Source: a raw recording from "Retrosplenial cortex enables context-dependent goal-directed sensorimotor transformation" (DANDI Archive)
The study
Thirsty head-fixed mice learn to lick for water within 1 s of a 3 ms deflection of one whisker, but only while one of two background noises plays; the noises alternate every 20 trials. The authors ask how context changes the flow of cortical activity from sensation to movement.

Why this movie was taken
It is one unselected excerpt from many sessions and may be uneventful. Awake female mouse PB190 (exact genotype not given) carries jRGECO1a, brighter with more neuronal population calcium. One widefield panel shows the left dorsal cortex through the cleared skull, without single-cell resolution. Anterior is right, lateral up, midline at the bottom; the top right corner is outside the brain. Grey shows dF/F minus each pixel's 25th percentile in the clip, -2.4% black to +11.8% white. Each frame averages 15 raw frames (0.15 s), hiding faster sequences. Blood volume and movement can also alter brightness; neither was corrected. Raw pixels are 27.8 µm, enlarged 2x. Whisker deflections: 2.9, 17.9 and 26.5 s; no-stimulus trial: 10.8 s. First licks: about 3.2, 11.8, 18.3 and 26.9 s. Other movements are unlisted, and the background noise is not stated.

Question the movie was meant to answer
Does cortical fluorescence change around whisker deflections, the no-stimulus trial and licks, and if so where and when?

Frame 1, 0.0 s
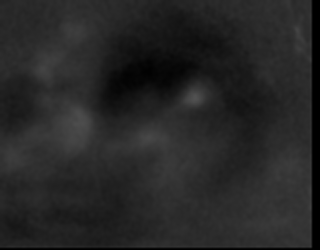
The neuronal populations of this mouse's left dorsal cortex are in a low, uneven state of ongoing activity, 2.9 s before the first whisker deflection. jRGECO1a brightens as calcium enters spiking neurons, so each point pools many cell bodies, dendrites and axons, including fibres arriving from elsewhere.

In mice generally, a whisker deflection travels through brainstem and thalamus to contralateral barrel cortex, then to secondary somatosensory and whisker motor cortex. Frontal areas, including tongue and jaw motor cortex, help turn that input into licking. The experiment asks how the background noise, which sets whether a whisker touch is worth a lick, alters this flow. The no-stimulus trial helps separate sensory from lick-related activity.

Most of the cortex now sits near its own baseline. A broad lateral-central territory, probably face and anterior whisker somatosensory cortex, lies about 2% below it at its deepest. A compact focus at its anteromedial edge, close to where tongue and jaw somatosensory cortex is expected, and weaker patches medially and posteriorly are raised by perhaps 1–2%. These may reflect spontaneous activity or unlisted mouth, limb, whisker or postural movement; atlas positions are only approximate, and reduced blood absorption could also brighten them. One frame cannot show whether they are rising or fading.

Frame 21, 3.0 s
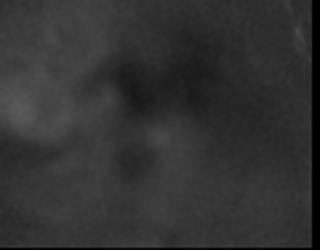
Spontaneous activity reorganises the whole cortex before the first whisker deflection. At 0.15 s medial and frontal populations rise together by roughly 2–3% with no listed event, and fall back by about 0.8 s; arousal or an unlisted movement could recruit them. A streak along the posterior midline and a vein brightens with this rise, so blood volume or brain movement may contribute there. The opening anteromedial focus and the deepest lateral-central depression were equally brief.

Probable whisker cortex also fires without touch, reaching about 3% near 1.7 s. By 2.5 s, populations in posterolateral cortex, probably visual and neighbouring association areas, were raised while central-medial cortex was low. The posterior elevation outlasts the deflection at 2.9 s but began before it, so the touch did not cause it.

About 0.1–0.2 s after touch, a small focus of about 1% appears where whisker barrel cortex is expected, at the posteromedial border of the low lateral-central territory, which had been about 1% below baseline just before. Its place and timing suit an early touch response, but it is weaker than the earlier spontaneous activity there. Frontal cortex shows no clear rise just before the first lick at about 3.2 s.

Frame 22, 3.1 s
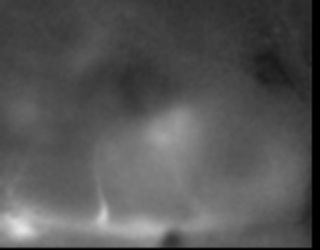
Broad medial and frontal cortex enters a more active state around the first lick at about 3.2 s, probably combining movement with any touch-evoked activity. This 0.15 s average includes the lick itself, so planning cannot be separated from execution; in a related task jaw opening begins about 0.1 s after the deflection and the tongue meets the spout at about 0.33 s (PMC13346651). The signal rises by roughly 3% medially and in an anterior arc that includes tongue, jaw and anterolateral motor cortex, and a central focus, barely visible at 3.0 s, reaches about 6%. That focus probably lies in limb sensorimotor cortex, so it may reflect a postural adjustment.

The weak spot at the expected whisker cortex no longer stands out, so any focal touch response was brief or is submerged in the broad rise.

The sharpest changes, bright streaks along midline vessels, are the least securely neural: mice expressing a calcium-insensitive red protein also brighten along the midline and frontally in a related task (PMC8285666), which points to blood or movement. The dark point within the streak barely departs from its own baseline, so it is probably an opaque skull landmark rather than a sign that the brain shifted.

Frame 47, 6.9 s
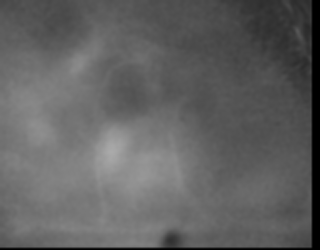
Tongue, jaw and limb cortex reach their lick-related peak between 3.3 and 3.5 s, just after the first lick, at about 8%, with the frontal arc at 5–6%, as tongue commands and sensory feedback would predict. Most of this falls below about 5% by 3.8 s. A lateral focus in front of the low face and whisker territory, close to tongue and jaw somatosensory cortex, stays near 5% until 4.2 s and fades by 4.5 s, so mouth-related drive outlasts the broad activation.

Limb and trunk sensorimotor cortex then takes over. A small focus at 4.5 s spreads to a sharply bordered territory near 10% at 5.1 s, dips, and reaches about 10% again near 5.9 s. It remains at roughly 7–9% until 6.9 s. Renewed rises mean repeated or sustained firing rather than slow calcium decay, and no listed event explains it; an unlisted limb or postural movement is likeliest.

Posterior cortex joins from about 5.4 s at near 7%, as does a small patch, active since 5.0 s, where auditory cortex is expected. Movement, arousal or self-made sound could recruit these areas, though uncorrected blood volume could contribute. The midline dark spot remains as the streaks fade, as a fixed landmark would.

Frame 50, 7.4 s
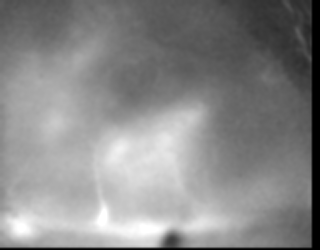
Limb and trunk sensorimotor cortex, as placed earlier, fires strongly again about 4 s after the lick and over 3 s before the no-stimulus trial. No listed event explains it; another limb or postural movement is likeliest. The leftover central focus had fallen to about 6% at 7.0 s, so the rise to roughly 10% at 7.4 s is fresh recruitment on top of lingering activity rather than slow calcium decay.

Posterior populations rise together with it. A patch in probable visual or association cortex climbs from 5% to over 8% between 7.0 and 7.2 s, while the limb core climbs from about 6% to nearly 9%, and the patch has not weakened at 7.4 s. This shared onset suits arousal or movement-related input reaching both, and the 0.15 s averages cannot order them. Probable face and whisker cortex stays lower across a sharp border, which argues against uniform brightening.

The intense midline band and vein-shaped streak follow vessels and appear within about 0.3 s, suggesting brain displacement or venous volume change with movement, perhaps atop retrosplenial activity.

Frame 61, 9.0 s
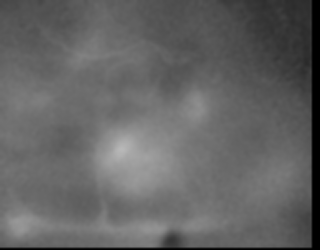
Almost the whole dorsal cortex is recruited at 7.5 s, then activity narrows to limb and trunk sensorimotor cortex, which holds its burst for about another second. At the peak, medial cortex exceeds 10%, posterior cortex reaches nearly that and frontal cortex about 6%, while probable face and whisker cortex stays lower; this is more than around the 3.2 s lick, although no event is listed. The central core exceeds 11.8% from 7.7 to 8.1 s and stays high at 8.7 s, when posterior and frontal signals have roughly halved. This narrowing suggests brief widespread arousal giving way to sustained drive of one body region, perhaps hindlimb or trunk. The anterolateral arm of the territory ends near tongue and jaw somatosensory cortex, so it may be forelimb or mouth; it fades by 8.6 s and briefly recovers at 8.9 s.

By 9.0 s the core retains only about 6–7%. That fall within 0.3 s suggests that firing dropped and calcium was being cleared, perhaps as a movement ended. Fine texture outside the brain, present from 7.7 to 8.7 s and then weaker, fits movement ending, but also warns of motion artefact.

Probable face and whisker cortex partly fills in from 8.7 s as small patches appear, without any listed touch. This ongoing change leaves an unsettled baseline 1.8 s before the no-stimulus trial.

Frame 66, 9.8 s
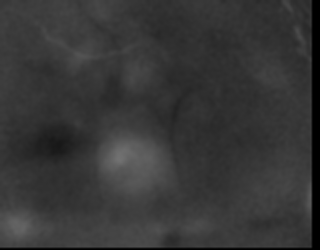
Most of the dorsal cortex falls quiet by 9.2 s, whereas the limb and trunk core keeps some drive for longer. The surrounding signal drops from about 3% toward 1%, but the core holds near 6% until 9.3 s, with a second focus briefly strengthening inside it, then declines to 3–4%. This plateau suggests continued firing, followed by calcium clearance as drive wanes. The smaller anterolateral focus, perhaps forelimb cortex, weakens, partly recovers by 9.4–9.6 s, then disappears.

A dark curved line along the core's anterior edge emerges from 9.2 s. It is probably a vessel absorbing more light as it dilates after the burst, though displacement could also expose it, and it may sharpen that border. Texture outside the brain returns at 9.2–9.3 s, so the earlier sign that movement had ended was premature.

Cortex just behind the core dips below baseline by 9.8 s, while a posteromedial patch, possibly retrosplenial, rises again. One second before the no-stimulus trial, activity is lower but still shifting.

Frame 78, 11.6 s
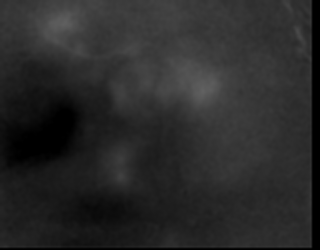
Posterior cortex, probably visual and neighbouring areas, abruptly falls well below baseline before the no-stimulus trial at 10.8 s. The small dip behind the limb core grows into a broad trough below −2.4% by 10.4 s, almost refills at 10.5 s, spreads again by 10.7 s, is gone by 11.1 s and partly returns at 11.6 s. Firing probably pauses repeatedly across a local population while calcium clears, as in brief synchronous silent states. Blood volume usually changes more slowly, and the smooth border does not follow vessels, but movement could contribute.

Limb and trunk cortex loses its drive by 10.2 s, apart from a brief return to about 2% at 10.7 s and a small focus at 11.6 s. No new focal activation accompanies the no-stimulus trial, and the posterior refilling continues a cycle that began earlier.

Anterolateral cortex, close to tongue and jaw somatosensory cortex, rises to about 3% from 10.1 to 11.1 s, fades by 11.3 s and strengthens again from 11.4 s, shortly before the lick. That rise suits lick preparation or small mouth movements, but its earlier appearance means it is not specific to this lick.

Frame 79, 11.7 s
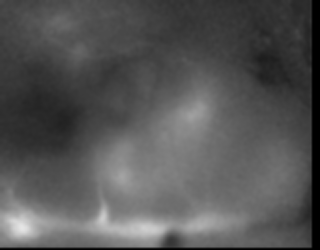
Broad medial and frontal cortex switches to a more active state around the no-stimulus lick, rising by roughly 4% within one 0.15 s step. The same territories rose around the 3.2 s lick. Since no whisker was deflected here, touch is not needed for this pattern. Movement preparation, body movement or arousal is likelier; the preceding frame shows no such rise, but this average includes the lick at about 11.8 s, so preparation cannot be told from execution.

The limb and trunk focus, faint at 11.6 s, reaches about 6%, perhaps with a postural adjustment. The anterolateral peak, also near 6%, appears only about 0.4 mm medial to the earlier spot. It still lies beside tongue and jaw somatosensory cortex, so the same or a neighbouring mouth or forelimb population may be recruited as licking starts. Probable face and whisker cortex stays lower, and the posterior trough partly refills.

Midline vessel streaks also return, so blood volume or brain displacement may add to the rise.

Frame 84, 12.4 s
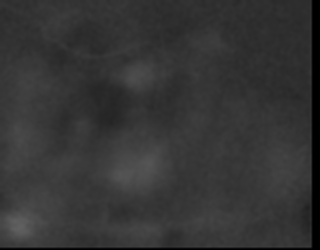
The medial and frontal cortex drops out of its active state within about half a second of the no-stimulus lick. Broad activity peaks near 11.8 s, around the lick, and has mostly fallen to about 1% by 12.4 s, so firing probably stopped soon after lick onset and calcium then cleared. Later licks are not listed, so I cannot say whether licking continues.

The populations fade in sequence. The anterolateral focus, in mouth or forelimb cortex, weakens by 12.0 s, while limb and trunk cortex stays active and outlasts the frontal arc, perhaps through a lingering postural adjustment. A weak lateral patch of 2–3%, probably tongue and jaw cortex, stands out as its surroundings fall from 12.0 to 12.2 s, which would suit tongue feedback, as I suggested after the 3.2 s lick.

Probable face and whisker cortex darkens as its neighbours remain raised, then partly refills. A small focus of about 2% appears there at 12.4 s without a whisker deflection, perhaps from whisking or spontaneous firing.

The vessel streaks collapse alongside the broad signal, so movement or blood volume may have exaggerated both its rise and fall.

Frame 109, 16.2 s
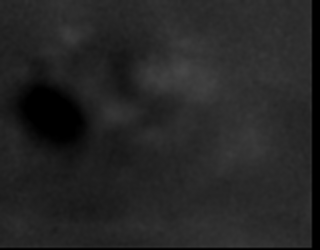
Posterolateral cortex, probably visual or association areas, swings from activity to deep local silence with no listed event to explain it. It rises to roughly 3–4% from 13.7 to 14.2 s, falls at 14.4 s and is back above 3% by 14.7 s; at 15.0 s a broad posteromedial elevation of about 3%, possibly retrosplenial, accompanies it. At 15.6 s a lower centre appears inside the raised patch, where a weak dip had formed at 14.4 s; by 16.2 s it has become a smooth oval below −2.4%.

The population probably stops firing together after its active phase and clears calcium, like the silent states of quiet wakefulness in other mouse studies. Its recurrence after the 10.4 s trough suggests that such pauses occur without a trial. The smooth, non-vascular border and the speed argue against blood volume alone, but movement was not corrected.

Limb and trunk cortex loses its remaining focus by 13.1 s, and frontal cortex stays quiet. An anterolateral focus beside tongue and jaw somatosensory cortex nevertheless reaches about 3% at 15.3 s, over 3 s after the listed lick, so activity there need not mark a first lick. Two small foci in probable whisker and face cortex at 13.1 s soon blur away, so focal activity there does not require a touch.

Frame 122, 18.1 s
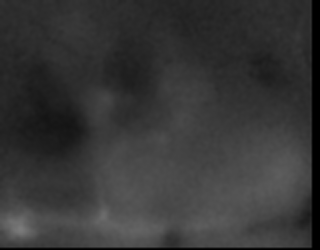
Medial and frontal cortex switches to a more active state 0.25–0.4 s after the 17.9 s touch, in the last 0.15 s before the lick, rising by roughly 2–3%. It suits movement preparation or onset, with touch or arousal possibly contributing; because jaw opening precedes spout contact in a related task (PMC13346651), the lick movement may already have begun. Limb and trunk cortex shows no strong focus yet. Midline vessel streaks return, so blood volume or brain displacement may contribute.

Silent states keep changing before touch. The posterolateral trough partly refills at 16.5 s, deepens as a crescent at 16.8 s and is gone by 17.6 s. Another low lies in anterolateral cortex at 17.6 s and more medially at 17.9 s, then is largely overridden; the posterior low partly returns.

A compact focus of nearly 2% stands out at 18.0 s where whisker barrel cortex is expected, 0.1–0.25 s after the touch, and is weaker by 18.1 s as the broad rise begins. A similar spot followed the first touch at 3.0 s, and unlicked touches evoke one at the same place in another recording of this mouse. It is therefore a credible touch response, although nearby foci also came and went from 16.5 s.

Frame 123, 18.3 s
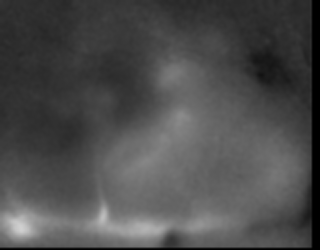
Limb and trunk sensorimotor cortex joins the medial and frontal activation as the first lick begins at about 18.3 s, 0.4 s after touch. The medial and frontal signal climbs from about 2% to 3–4%, and an oblique band through limb cortex reaches 4–5%, ending in a small focus on the border between forelimb and tongue and jaw cortex. This limb component appears only after the broad rise has begun, so it may accompany the movement, perhaps with a postural adjustment, rather than prepare it.

A second focus of about 4% appears farther lateral, in front of the low face and whisker territory, and may be tongue and jaw cortex receiving lick commands or feedback; a lateral focus outlasted the 3.2 s lick in the same place. The compact whisker-cortex focus loses contrast against its surroundings, as expected if the touch response was brief.

The posterolateral trough partly refills, while a small spot near the anterolateral edge of the brain darkens further, from a local pause or an optical effect. Midline vessel streaks sharpen again, so blood volume or displacement may inflate the broad rise.

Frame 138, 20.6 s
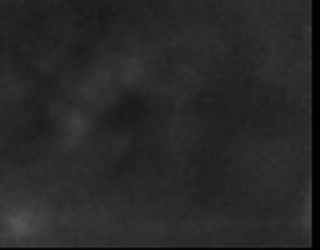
The medial, frontal and mouth cortex reaches its lick-related peak within 0.3 s of the lick and then shuts down in two stages. In the average from 18.4 to 18.6 s, limb cortex, tongue and jaw cortex and the frontal arc form a continuous territory at about 6–8%, strongest where tongue and jaw somatosensory cortex is expected and bordered sharply by low face and whisker cortex. It is already slightly weaker at 18.6 s, and by 19.1 s most of it has fallen to 2–3%, so firing probably dropped soon after the peak and calcium was cleared.

The lateral focus, probably mouth or jaw cortex, and a weak frontal arc remain until about 19.8 s, as continued licking and tongue feedback would predict, though later licks are unlisted. Near baseline at 20.6 s, only faint foci remain posteriorly.

Midline vessel streaks stay bright through 19.5 s, so the cortical fall is not simply theirs. The anterolateral dark spot disappears with them by 20.0 s, which favours an optical effect over the local pause I considered. Probable face and whisker cortex deepens its low until 20.1 s, then partly recovers.

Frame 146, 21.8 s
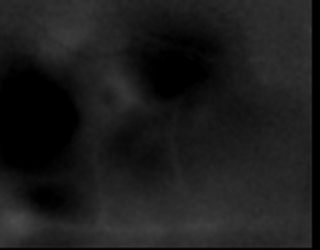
Posterolateral cortex, probably visual or association areas, begins switching rapidly between activity and silence about 2.4 s after the listed lick. A trough rimmed by raised signal appears at 20.7 s, refills by 21.0 s, becomes a focus of about 2–3% at 21.1 s, then drops below −2.4% by 21.3 s. Alternating synchronous firing and silence is likely, resembling the slow rhythms of quiet wakefulness seen in other mouse studies.

Anterolateral cortex, close to tongue and jaw somatosensory cortex, falls silent separately: its low starts at 21.1 s, deepens by 21.6 s and slightly shrinks by 21.8 s, as the posterior trough expands and a smaller one opens medially. Limb and frontal cortex show no strong burst, although the posteromedial signal rises briefly at 21.6 s.

The posterior fall within about 0.2 s is fast but not impossible for the indicator: its published half-decay is about 0.11–0.18 s in transgenic mice and 0.39 s after viral delivery (PMC6181368). If firing stops from a raised ongoing level, calcium clearance could produce most of it. Blood volume usually changes too slowly, and the smooth borders do not suggest vessel displacement, but neither is excluded.

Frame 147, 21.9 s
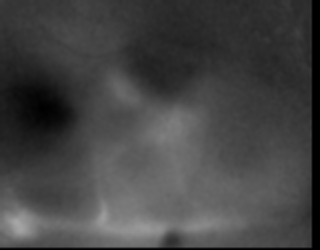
Medial and frontal cortex abruptly leaves its low, patchy state, 3.6 s after the last listed first lick and 4.6 s before the next whisker deflection. The signal rises by roughly 3-4% in one 0.15 s step, and a focus of about 4% appears in probable limb sensorimotor cortex. This resembles the rises around all three earlier licks, so that pattern is not specific to a trial or its first lick, and lick preparation becomes a weaker explanation. Arousal or an unlisted movement, possibly another lick, could recruit these areas together.

The silent states lift at the same time: the anterolateral low mostly refills, the smaller medial low disappears, and the posterior trough shrinks to a core. Shared arousal-related input probably overrides these local pauses. An elongated focus just beside the expected whisker barrel cortex also strengthens without touch, a reminder that a spot there cannot prove a whisker response by itself.

Midline vessel streaks return, so blood volume or displacement may inflate the rise.

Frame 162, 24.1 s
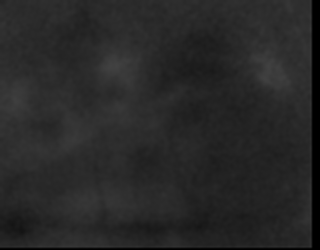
Medial and frontal cortex peaks at 22.1 s, ends its unlisted activation quickly, then limb and trunk sensorimotor cortex fires a separate, more confined burst. At the peak, limb and tongue or forelimb cortex reaches nearly 6% and the frontal arc about 4–5%, much as around the listed licks, while the posterior trough has mostly refilled; it is already weaker at 22.2 s, and by 22.6 s only a faint medial-central band remains.

Activity flickers back to nearly 3% at 22.8 s and reaches about 4% at 23.1–23.3 s, centred more posteromedially, probably in hindlimb or trunk cortex, with a sharp border against low face and whisker cortex. Frontal cortex stays quiet, so the limb circuit can be recruited without the broad activation. A postural or limb movement is likely; faint texture outside the brain at 23.1 s supports movement but also warns of artefact. The burst fades through 23.4 s and is gone by 23.7 s.

A compact posteromedial low, possibly a local pause in retrosplenial or medial visual cortex, then appears and largely refills by 24.1 s. Only weak lateral foci of about 1% remain, leaving a quieter cortex 2.4 s before the next touch.

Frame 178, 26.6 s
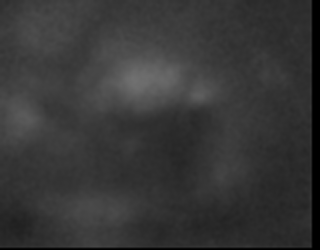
Lateral somatosensory cortex shows a clear touch response candidate, 0.05–0.2 s after the 26.5 s deflection and before the lick at about 26.9 s. A broad focus reaches nearly 4%, with a smaller anteromedial one near 2–3%, beside tongue and jaw cortex; medial-anterior cortex, perhaps whisker motor, rises only to about 1%. This confined rise without midline vessel streaks suits incoming thalamic drive better than licking or displacement. Its peak, however, lies somewhat in front of the expected whisker barrel cortex, where the signal reaches only 1–2%, so neighbouring barrels, face cortex or spontaneous activity may contribute; weak foci were already nearby at 26.0–26.3 s.

Before touch, a far posterolateral population, possibly auditory cortex, rises from 24.3 s to about 5% at 24.6 s, then fades over more than a second; no sound onset is listed. A lateral population in front of whisker cortex, close to tongue and jaw somatosensory cortex, falls silent at 25.4 s and again at 25.8 s, when it reaches about −2.3%, and has refilled by 26.0 s, so the touch did not end that pause. Whisker cortex itself stays near baseline or above it. A separate posteromedial pause at 25.4 s is gone by 25.8 s.

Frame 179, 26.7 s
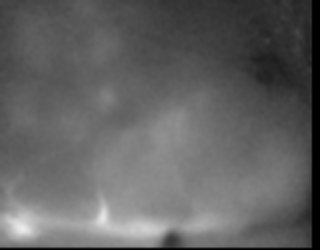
Medial and frontal cortex switches abruptly into a broad active state 0.2–0.35 s after touch, just before the lick at about 26.9 s, while the confined lateral response loses its prominence. Populations near baseline at 26.6 s rise by roughly 4–5% medially and about 4% frontally, with only slight extra strength in probable limb cortex.

The broad lateral focus falls from nearly 4% to about 3% and blends into its rising surroundings. A compact focus of about 4% now stands out posteromedial to it, where whisker barrel cortex is expected, having grown from about 2% at 26.6 s. Spots in this place also followed the touches at 2.9 and 17.9 s, so barrel cortex probably responds to the deflection here too, although spontaneous foci have also appeared there.

This order, focal then broad, suits sensation leading to a lick. However, similar broad rises at 11.7 and 21.9 s had no touch, so arousal or movement could recruit these areas separately; in a related task most widespread cortical activation before licking was attributed to preparatory movements (PMC8285666). Midline vessel streaks and the spot that darkens at the anterolateral edge of the brain return together, which supports an optical origin for that spot and suggests that blood volume or displacement may inflate the rise.

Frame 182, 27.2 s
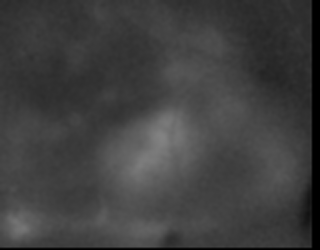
Limb sensorimotor cortex peaks around the lick, then keeps its drive as the broader active state collapses. At 26.9 s an oblique band through probable limb cortex reaches about 7%, with the frontal arc near 4%. By 27.2 s the band still holds 4–5%, perhaps through a postural adjustment, while the frontal arc falls to about 2% and most other medial cortex to about 1%.

A weak anterolateral territory, probably mouth or jaw cortex, separates from its surroundings at 27.0 s at about 3.5% and falls to about 2% by 27.2 s. Similar lateral activity followed the earlier licks, so tongue commands and feedback are a likely source.

Probable whisker and face cortex loses both foci by 26.9 s and drops toward baseline while its neighbours remain active. The candidate touch response was therefore brief, consistent with local inhibition ending it.

The sharpest broad fall, from 27.0 to 27.2 s, coincides with collapse of the midline vessel streaks and fading of the anterolateral dark spot, so displacement or blood volume probably exaggerated it; the persistent limb band is more securely neural.

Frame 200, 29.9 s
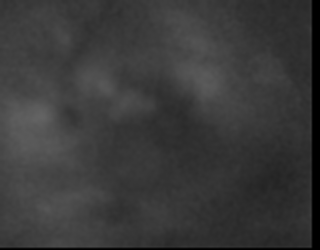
Limb sensorimotor cortex loses its lick-period drive within about half a second, falling from nearly 5% to 1% by 27.6 s and to baseline by 28.1 s, so the persistence I described was brief. The weak mouth or jaw territory fades with it, giving no sign of prolonged lick-related drive.

The cortex then returns to shifting local activity. Probable whisker and face cortex, partly below baseline at 27.6 s, rebounds to about 2% at 28.1 s and breaks into small changing foci, 1.6 s after touch. Spontaneous firing or whisking is likelier than a delayed touch response. Probable visual cortex falls silent at 28.5 s, recovers by 28.9 s and dips again at 29.3 s, just after a lateral pause at 29.1 s that coincides with a posteromedial rise to about 2%; the posteromedial signal then drops below baseline at 29.4 s and has refilled by 29.9 s. Their smooth borders and different timing suggest local network pauses rather than one global blood-volume change.

Posterolateral and anterolateral populations now reach 2–3%. With frontal cortex quiet and no listed event, the anterolateral rise need not mean licking.

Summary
Spiking lets calcium into neurons, so jRGECO1a shows where populations are active. Here, left dorsal cortex alternates between patchy local activity and brief broad recruitment. Medial and frontal cortex activated abruptly just before or during all four listed licks (3.1, 11.7, 18.1 and 26.7 s), and similarly at 0.15, 7.4 and 21.9 s without a listed event. The lick-related rises mostly collapsed within about a second, probably as firing dropped and calcium was cleared.

Limb and trunk sensorimotor cortex, placed by position, joined these states to varying degrees. It was also strongly active on its own from 4.5 s to about 9 s, with peaks near 5.1, 5.9 and 7.5–8.1 s, and more weakly at 23.1 s, probably with unlisted movements. A lateral territory near tongue and jaw cortex outlasted the broad rise after licks.

Between broad states, local populations fell silent, most deeply in posterolateral cortex (10.4, 16.2 and 21.3–21.9 s), and also near tongue and jaw cortex (21.6 and 25.8 s), then recovered. A small focus appeared at the expected whisker barrel cortex after each touch. By 29.9 s, only weak local activity remained.

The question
Partly. Fluorescence changes around every lick: medial, frontal, limb, tongue and jaw cortex rise abruptly and peak within about 0.3 s after lick onset. The rise clearly starts before spout contact at 18.1 and 26.7 s; at 3.1 and 11.7 s the 0.15 s average includes the lick. Since jaw movement precedes contact in a related task (PMC13346651), even the early rises may be movement. The no-stimulus trial shows no clear new focus at 10.8 s, but the same broad rise accompanies its lick, so touch is not required. The unlisted rises show that the pattern is not specific to listed first licks.

A touch response is likely but small. A compact focus at the expected whisker cortex stands out at 3.0, 18.0 and 26.7 s by under 1% from its surroundings, and this mouse shows it at the same place after three unlicked touches in another recording. Similar foci also arise without touch (0.15 and 4.8 s). The broader 3–4% lateral rise at 26.6 s lies slightly in front of it. Three touches, 0.15 s averaging and uncorrected movement and blood volume prevent firm conclusions, and context cannot be tested here.

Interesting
1. Posterolateral cortex repeatedly falls silent in nearly the same place (16.2 and 21.9 s). This could be local synchronous pausing during quiet wakefulness. Local dips were weaker in two clips from a mouse with a calcium-insensitive protein, so I am fairly sure the drops are not only blood or movement, but less sure they reflect silent neurons. Electrode recordings there, with pupil tracking and a haemodynamic reference channel, would test it.

2. Limb and trunk cortex bursts more strongly away from licks than around them, and its core outlasts its surroundings (9.0 s). It may represent sustained movement or posture of one body region. Confidence is moderate for localised activity, low for the body part. Limb video and stimulation mapping would test it.

3. Broad activation repeatedly coincides with bright midline vessel streaks (7.5 and 21.9 s). Arousal or movement may recruit cortex while altering venous volume or shifting the brain; calcium-insensitive mice also brighten along the midline and frontally in a related task, though less (PMC8285666). The midline dark spot is probably a fixed skull landmark and says nothing about displacement. The association is clear, its cause unknown. Motion registration and reflectance imaging in this mouse would estimate the neural share.

